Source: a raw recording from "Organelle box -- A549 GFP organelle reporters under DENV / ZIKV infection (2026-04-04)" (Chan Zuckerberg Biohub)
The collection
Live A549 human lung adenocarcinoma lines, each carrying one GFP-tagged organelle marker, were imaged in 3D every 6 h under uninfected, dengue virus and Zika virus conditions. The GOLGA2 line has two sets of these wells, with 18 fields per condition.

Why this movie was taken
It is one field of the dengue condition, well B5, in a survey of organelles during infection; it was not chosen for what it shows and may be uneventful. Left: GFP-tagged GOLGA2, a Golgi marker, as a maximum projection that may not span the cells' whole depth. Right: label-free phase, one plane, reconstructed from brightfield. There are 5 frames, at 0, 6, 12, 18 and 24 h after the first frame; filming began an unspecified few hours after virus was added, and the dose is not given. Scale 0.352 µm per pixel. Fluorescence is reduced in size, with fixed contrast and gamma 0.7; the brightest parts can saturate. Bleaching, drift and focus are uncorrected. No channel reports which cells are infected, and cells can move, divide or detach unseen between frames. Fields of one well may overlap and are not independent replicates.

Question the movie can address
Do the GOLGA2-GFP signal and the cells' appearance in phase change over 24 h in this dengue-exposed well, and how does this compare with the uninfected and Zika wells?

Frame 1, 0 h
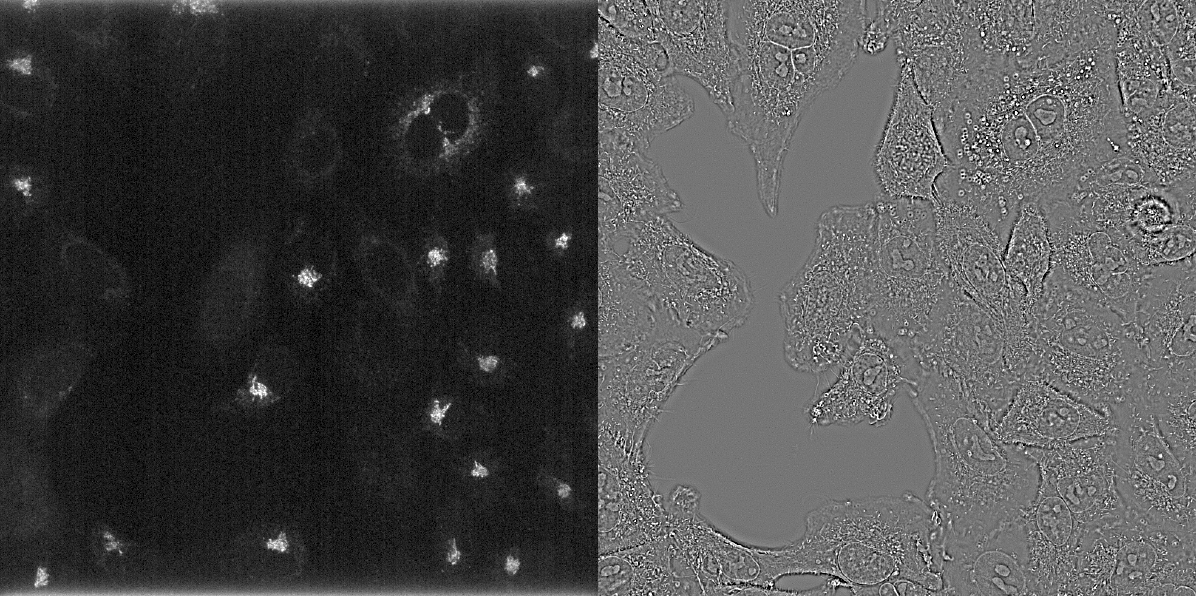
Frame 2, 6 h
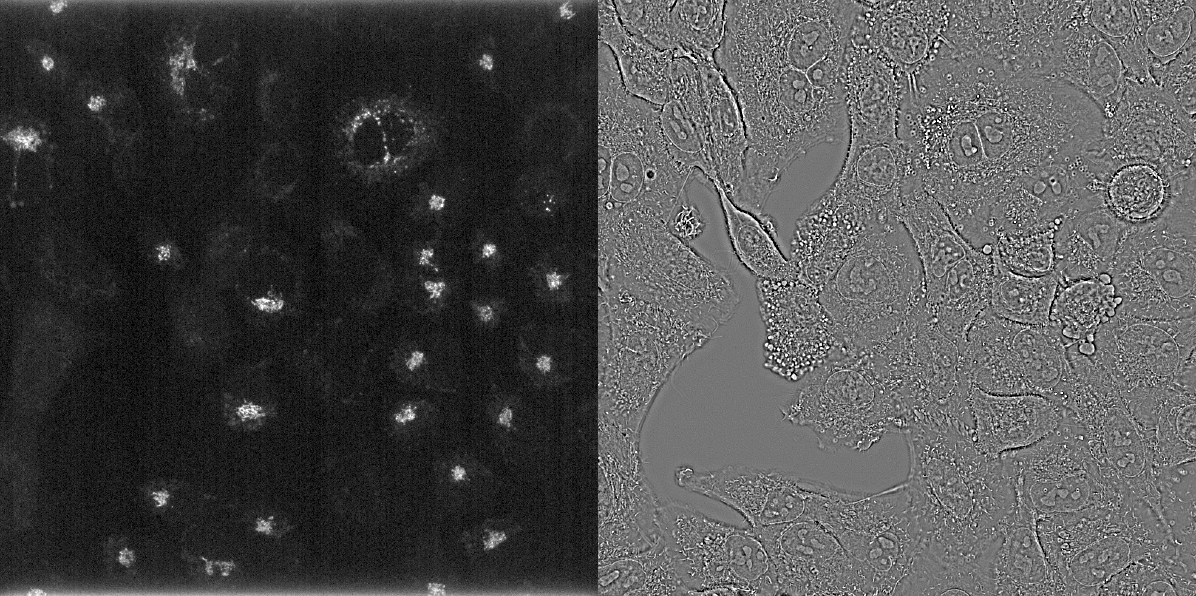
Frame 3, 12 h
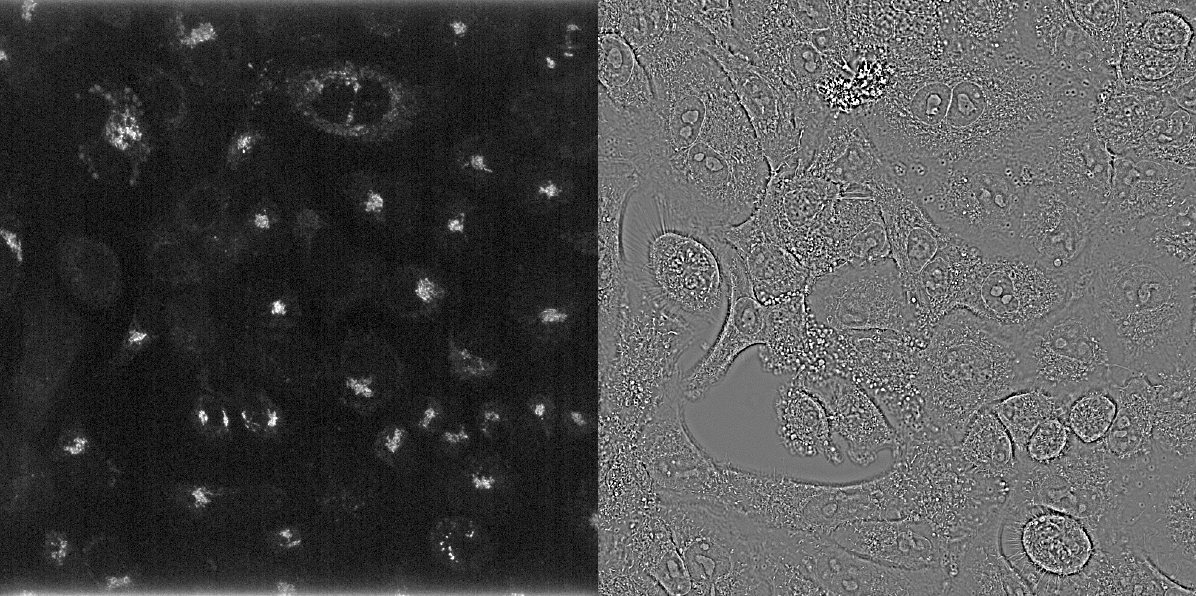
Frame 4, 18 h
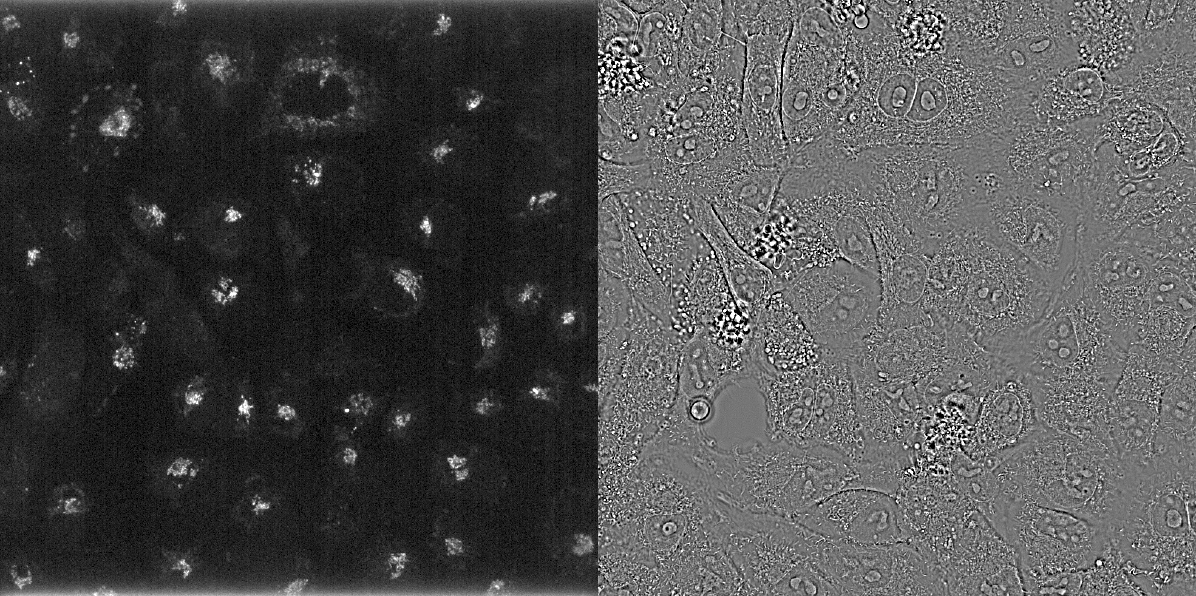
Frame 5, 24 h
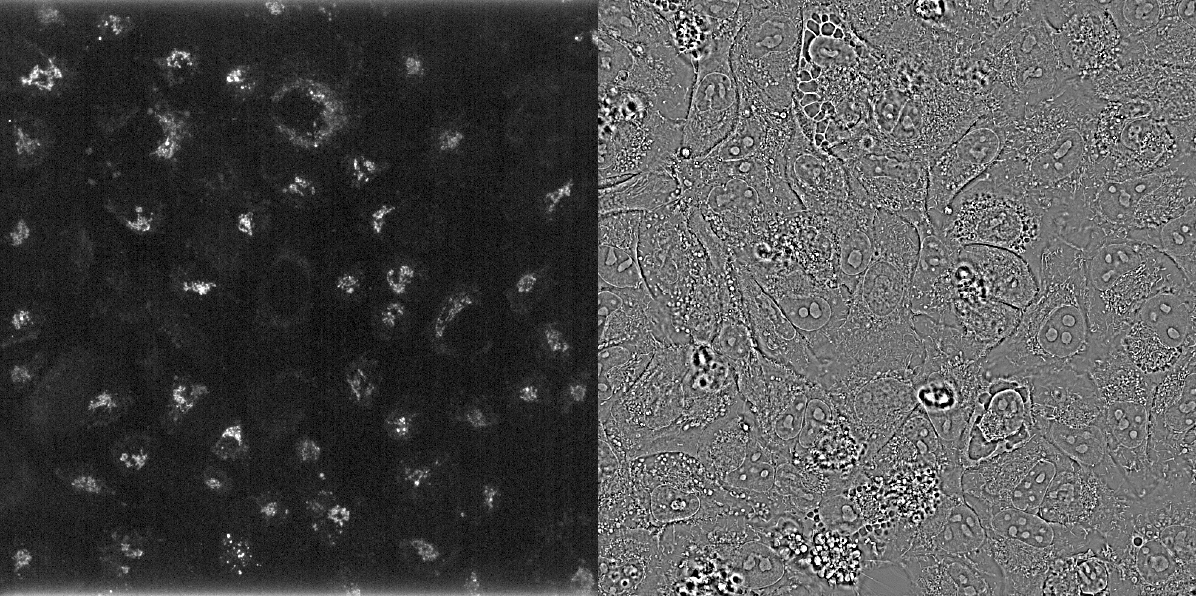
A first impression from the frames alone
Late opening of the Golgi that stays juxtanuclear: ribbons loosen without scattering. Seen: most labelled cells have one dense GOLGA2 knot to 12 h. By 18 to 24 h many clusters are beaded, stretched or open, yet remain beside the nucleus. My earlier measurements put loose or broken outlines at about 9% at 0 h and 34% at 24 h, with a similar rise in a second field of the same well, little change in two uninfected fields, and an earlier, stronger change in two Zika fields. Known: full dispersal usually follows loss of microtubules or dynein, whereas loss of lateral tethering unlinks stacks that can stay near the centrosome. Inference: infection may weaken stack linking or swell nearby membranes while minus-end transport persists. Stress, focus and well effects remain possible, and no channel marks infection.

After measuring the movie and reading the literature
Golgi loosens over a day in virus wells
In three filmed fields from two dengue-exposed wells, 80 of 102 Golgi clusters had a loose, gappy outline after 24 h, against 13 of 59 in one field from each of two uninfected wells; by eye most stayed beside the nucleus, but which cells were infected, and what causes the loosening, are unknown.

What is not tested comes first. No channel marks infection, microtubules, stack linkers or viral compartments; there are no z-stacks; distance to the nucleus and cell type (mononucleate, interphase) were not measured; no cell was followed. Cause and mechanism are therefore open.

What is seen is a loosening of the Golgi. At 24 h, 80 of 102 GOLGA2 clusters in three fields of two dengue wells had a gappy outline (solidity below 0.8), against 13 of 59 in one field from each of two uninfected wells and 20 of 22 in one Zika field. The main movie went from 6 of 17 to 33 of 41. Its median compactness fell from 0.86 to 0.66, a second field of the well and dengue well B2 did likewise, and the uninfected fields stayed at 0.85. Semi-blind scoring agreed: 35 of 47 dengue crops against 4 of 32 uninfected. Cell-level p values overstate certainty with only five wells.

Two parts of the first description weaken. 'Dense to 12 h' is not clean: the loose tail reaches 34% by 12 h, and well B2 already had 11 of 21 loose clusters at the first frame. 'Without scattering' is supported by eye (1 of 47 dengue crops scattered; overlays), but the segmentation undercounts scattered Golgi, and 4 of 14 Zika crops were scattered. Fragment number barely changed in the main movie (p = 0.052), and overall spread differed from uninfected only at 24 h.

Equal blurring, peak adjustment and exclusion of granular cells leave the dengue difference. A projection that misses part of the depth, or flatter cells, could still contribute. Granularity rises in the same wells, so general damage or bystander signalling remains possible, as do inoculum and plate effects.

The nearest opened paper, PMC8699624, shows GM130 loosening into a structure held at the juxtanuclear viroplasm in Zika-infected SNB19 cells, with dengue viroplasms slower. That is my leading account, at about 35%. Phase showed no compartment, and Zika is stronger here at 18 h but hardly ahead at 12 h. Golgi stress, reported for both viruses with cytoplasm-wide dispersal at 48 h (PMC8648732), is a rival. The reader's weakened-linking idea is compatible but untested.

No paper accompanies the record. What is left as new is a live count in dengue-exposed A549 wells beside Zika and uninfected fields. The decisive test is viral antigen plus an ER marker at 18 to 24 h, with antigen-negative neighbours scored in full stacks.

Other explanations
1. Golgi stress from secretory load, about 20%. For: PMC8648732, GM130 expansion or fragmentation with both viruses. Against: there, fuzzy cytoplasm-wide dispersal at 48 h; here it looks local.

2. Weakened stack tethering with minus-end transport intact (the first reader's idea), about 10%. Fits the look; nothing tests it, and at 0.35 µm per pixel unlinked stacks cannot be told from a stretched continuous ribbon.

3. General cytopathic stress or bystander signalling, about 15%. For: phase texture over the Golgi rises at 24 h in virus wells (33.9 to 39.3 main, 35.6 to 51.1 Zika) but not in uninfected; the few granular uninfected B4 cells were loose (n = 3). Against: dengue clusters without granular texture open equally (main 0.63, n = 22, versus 0.70, n = 19) and texture does not correlate with solidity in dengue at 24 h (r = -0.06). Not separable in Zika, where only 2 of 22 clusters lacked texture.

4. Inoculum, medium or plate position, about 10%. Mock treatment is not stated; few wells. Against: absent at frame 1, repeated in both well sets.

5. Projection, focus, bleaching or display, about 8%. Overlaying depths fills gaps rather than making them, but a projection that misses part of the depth can cut a ribbon, and a flatter cell or turned Golgi looks wider; without z-stacks this stays open. Equal in-plane blurring kept the difference, but that does not match axial focus. Dimming without opening occurred in uninfected B1.

6. Mitosis, about 2%: dividing cells occur in all conditions and are too few for 80/102.

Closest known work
Nearest: PMC8699624 (opened). Same: GM130 loosens from one unit into a more dispersed structure kept at the juxtanuclear viroplasm in Zika infection at 24 h; DENV-2 forms similar viroplasms, mature at 48 h. Differs: SNB19 cells, fixed, viral marker; the Golgi result is for Zika, and I saw no DENV Golgi time course in the passages read.

PMC13517270 (opened, passages). Same: more dispersed Golgi at the Zika compartment, and similar with NS3 alone. Differs: Zika, SNB19.

PMC8648732 (opened). Same: GM130 expansion or fragmentation with DENV and ZIKV. Differs: Vero, BHK-21, C6/36; fixed at 48 h; dispersal throughout the cytoplasm.

PMC10754076 (opened, passages). Same: live imaging of perinuclear ER-derived compartments in Zika from 16 hpi, also found for DENV. Differs: ER, not Golgi.

PMC7925091 and PMC11627363 (abstracts only): Golgi fragmentation in HCV infection; swelling and fragmentation in avian-influenza-infected A549.

Left as new: a live count of Golgi loosening in A549 wells exposed to dengue, with same-experiment Zika and uninfected fields.

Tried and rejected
Resolution: equal blur at sigma 1.5, 2 and 3 px; the difference stayed (main versus uninfected p from 2e-8 to 5e-5), though at 3 px medians are close, 0.94 versus 0.96.
Dimming: peak fell in uninfected B1 without opening; regression on peak at 24 h left a dengue effect of -0.14 ± 0.03.
Granular clumps over the Golgi: no difference in dengue; not separable in Zika (n = 2 clear).
Replication compartment visible in phase: no ring found.
Infected and uninfected subpopulations: histograms shift without a clean split.
Fragment count: weak in the main movie (p = 0.052).
Not run: nuclear distance, cell tracking, cell-cycle sorting, z-stack check, remaining fields.

